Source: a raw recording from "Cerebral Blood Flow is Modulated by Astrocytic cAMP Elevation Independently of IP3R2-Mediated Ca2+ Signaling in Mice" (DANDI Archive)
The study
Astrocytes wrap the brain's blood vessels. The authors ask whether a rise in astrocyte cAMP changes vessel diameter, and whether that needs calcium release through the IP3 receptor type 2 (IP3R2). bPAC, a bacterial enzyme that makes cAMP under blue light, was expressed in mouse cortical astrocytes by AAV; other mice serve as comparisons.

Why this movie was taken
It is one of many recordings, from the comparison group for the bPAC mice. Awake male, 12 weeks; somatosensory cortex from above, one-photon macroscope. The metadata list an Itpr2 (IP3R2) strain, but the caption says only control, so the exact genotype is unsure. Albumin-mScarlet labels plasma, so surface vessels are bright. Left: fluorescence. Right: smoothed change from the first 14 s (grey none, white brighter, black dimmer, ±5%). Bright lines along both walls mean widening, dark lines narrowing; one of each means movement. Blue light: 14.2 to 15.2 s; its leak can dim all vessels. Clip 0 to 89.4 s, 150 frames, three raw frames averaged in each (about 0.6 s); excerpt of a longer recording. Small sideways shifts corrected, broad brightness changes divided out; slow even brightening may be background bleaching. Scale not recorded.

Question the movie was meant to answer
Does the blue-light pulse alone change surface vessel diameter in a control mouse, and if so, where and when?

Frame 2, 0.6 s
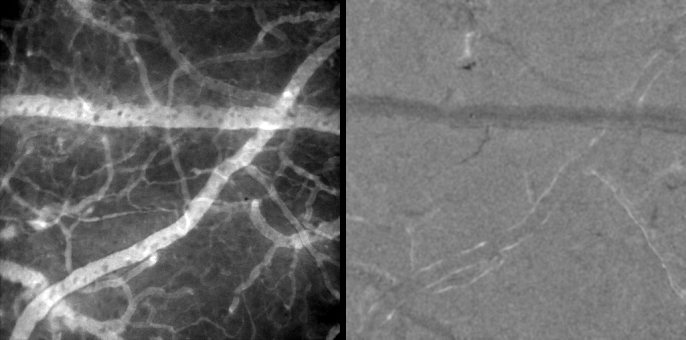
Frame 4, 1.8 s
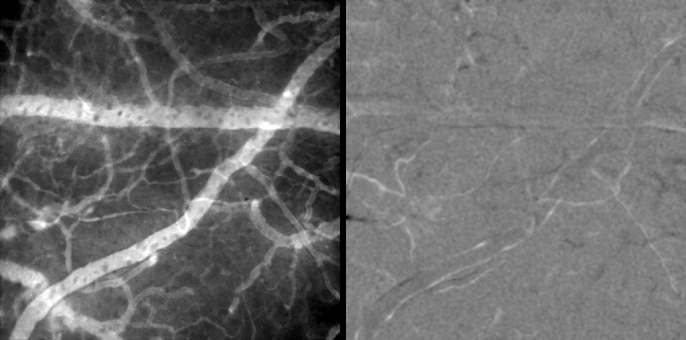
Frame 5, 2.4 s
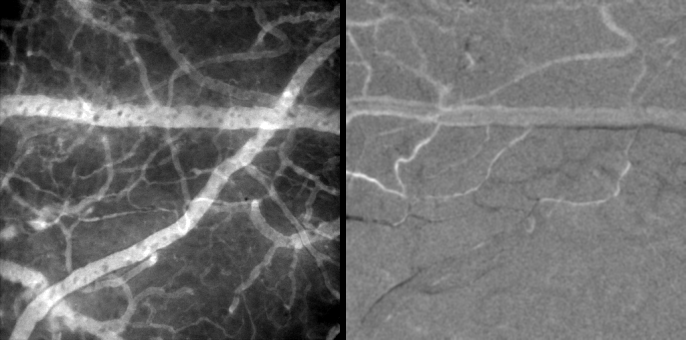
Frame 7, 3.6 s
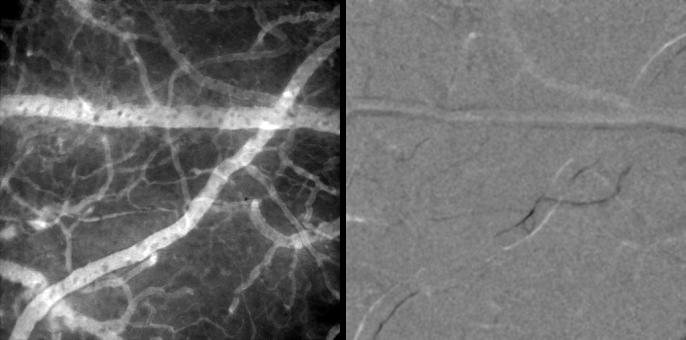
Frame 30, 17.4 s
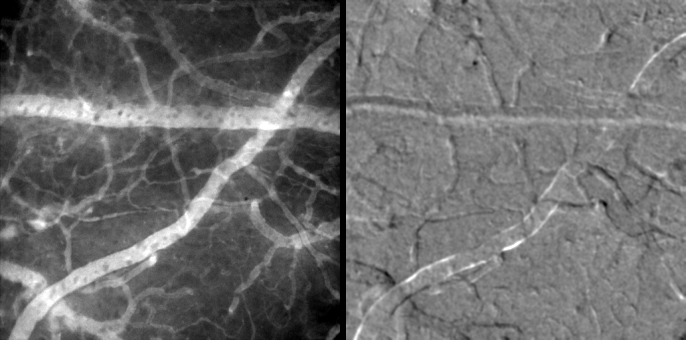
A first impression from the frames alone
Brief arterial dilation locked to the blue-light pulse in a mouse without bPAC. Frames: paired bright wall lines appear from 14.4 s along the trunk and branches, are very strong at 15.0 s and partly remain at 17.4 s. My notes measured 11 to 22% widening, several times any other wave in the clip, and a similar event in a second recording of this mouse but hardly in another control mouse. Known: blue light can relax arteriolar smooth muscle directly, and startle or movement also dilates pial arteries. Inference: the light-only baseline is not silent in this animal, so early arterial change in bPAC mice need not come from astrocyte cAMP. Relief-like tissue shading at the same moment favours movement or arousal as a contributor.

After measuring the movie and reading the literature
Blue light flash briefly widens control mouse's artery
In both recordings opened from one awake control mouse, a one-second blue flash was followed within about two seconds by a 12 to 21% widening of a brain-surface artery; a closely similar experiment already reports this in control mice, and whether the cause is startle or the light itself was not tested here.

What could not be tested comes first: no movie here films the mouse, triggers a sham, or varies the light. The dilation is seen; its cause is inferred.

After a one-second blue flash in this control mouse, one artery and its branches widened briefly. The trunk grew 12.5% in its lower part, 14.3% in the middle and 21.2% above the crossing, peaking at 15.6 s, with both walls moving outward; its largest wave elsewhere was 7.5%. The large crossing vessel did not widen with it. Simulated light leak changes the measured width by 0.0%; blur or smear from averaging three raw frames changes it by about 3% at most. Processing therefore did not make this. The first reader's 11 to 22% is confirmed.

A clear response appears in 2 of 4 control recordings, both from this mouse. One recording from another subject shows 8%, less than its own spontaneous 15%; one shows at most 1.8%. In that last case the leak is visible and the artery later dilates 12% by itself, so neither the flash nor the vessel had failed.

Blue light can relax arterial muscle directly, as shown in anaesthetised mice (PMC5290324). Or the awake mouse sees the flash and startles. I favour startle at about 60%, with direct light at about 30%; both may act. For startle: the variation between animals, similar light-free dilations in other controls, and tissue that is displaced one frame before the artery widens in 2 of 3 responding recordings, one of them barely above noise. Running mice dilate pial arteries by about 20% (PMC4181491). Against it: in the main movie displacement and widening begin together, and tissue moves partly outward as a swelling artery would push it. Later in the clips, tissue steps do not predict dilation in any of the 4 control recordings, and one recording has its largest steps with no dilation. Local light dose is unknown. Six-tenths-second frames and a spontaneous upswing just before the flash hide the true onset.

The finding is not new. PMC10487464, with closely similar methods (awake mice, thinned skull, same plasma label, macroscope), reports 17.9 +/- 1.2% dilation in control mice (14 arterioles, 5 mice) to a blue LED, suggests startle, and adds that direct light cannot be excluded. What remains is one more example with a shorter pulse. The source paper could not be read; its record lists control and startle comparisons.

The warning stands for this mouse and agrees with that paper: early dilation after a flash in an awake bPAC mouse cannot by itself be credited to astrocyte cAMP. Neither bPAC movie opened (0 of 2) shows a clear brief early dilation, so this sample does not show that the problem affected the bPAC results.

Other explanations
(a) Direct photorelaxation of arterial muscle: about 30% as the main cause, and may add to startle. For: blue light dilates arteries and not veins in naive anaesthetised mice; 14 +/- 9% to a 100 ms pulse (PMC5290324); here the artery-like trunk widens and the large horizontal vessel does not. Against: at most +1.8% in rec_16130383 despite visible leak and a reactive artery (1 of 4 recordings). Not excluded: light dose at each artery is unknown, and windows differ in clarity. (b) Spontaneous vasomotion by chance: about 5%. For: spontaneous 12 and 15% events occur in other controls. Against: 2 of 2 recordings of this mouse peak at frames 27 and 28 and nowhere else. (c) Leak, focus, averaging or registration artefact: about 2%. Against: a check simulations, opposed wall movement, non-responding neighbouring vessel. (d) Unlisted light-sensitive protein in this control: about 3%; record says control, Itpr2 strain, genotype unsure; not testable.

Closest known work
PMC10487464 (opened), the nearest: awake mice, thinned skull, somatosensory cortex, macroscope, AAV8-P3-Alb-mScarlet, blue LED 3 s about 3 mW. Control mice dilated 17.9 +/- 1.2% (14 arterioles, 5 mice), not different from opsin mice. The authors suggest seeing the LED and startle, and say direct light cannot be excluded. Same: the finding, size, preparation and both explanations. Different: 3 s pulse, 9-cis-retinal given, C57BL/6 controls, about 10 s response. Left as new: nothing beyond another example with a 1 s pulse. PMC5290324 (opened): direct light dilation of arteries; anaesthetised, fibre through a window. PMC4181491 (opened, a check, abstract): running dilates pial arteries, most dural vessels constrict; no light. PMC4686123 (not opened, abstract seen): light in brain activates the retina and evokes behaviour; no vessels.

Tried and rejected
First motion script failed, replaced by gradient-based window displacement, then repeated with contrast loss fitted. Relief shading in the main movie as proof of body movement: rejected, because tissue moves outward on opposite sides and starts together with the artery. Tissue steps as a general predictor of dilation: rejected (all |r| at most 0.19). My earlier statement that a 0.48 px displacement marks the spontaneous dilation in rec_16130383 is narrowed: that was the largest of three windows; the median was 0.28 px at frame 105. Latency as a discriminator: rejected (pre-existing upswing, 0.6 s frames). bPAC movies as an early-dilation comparison: weak, vessels blurred, spontaneous waves 9 to 18%. Later 4 to 5% narrowing of the horizontal vessel as a dural sign of movement: suggestive only; identity unknown, and in rec_16130369 it is noisy and does not recover.

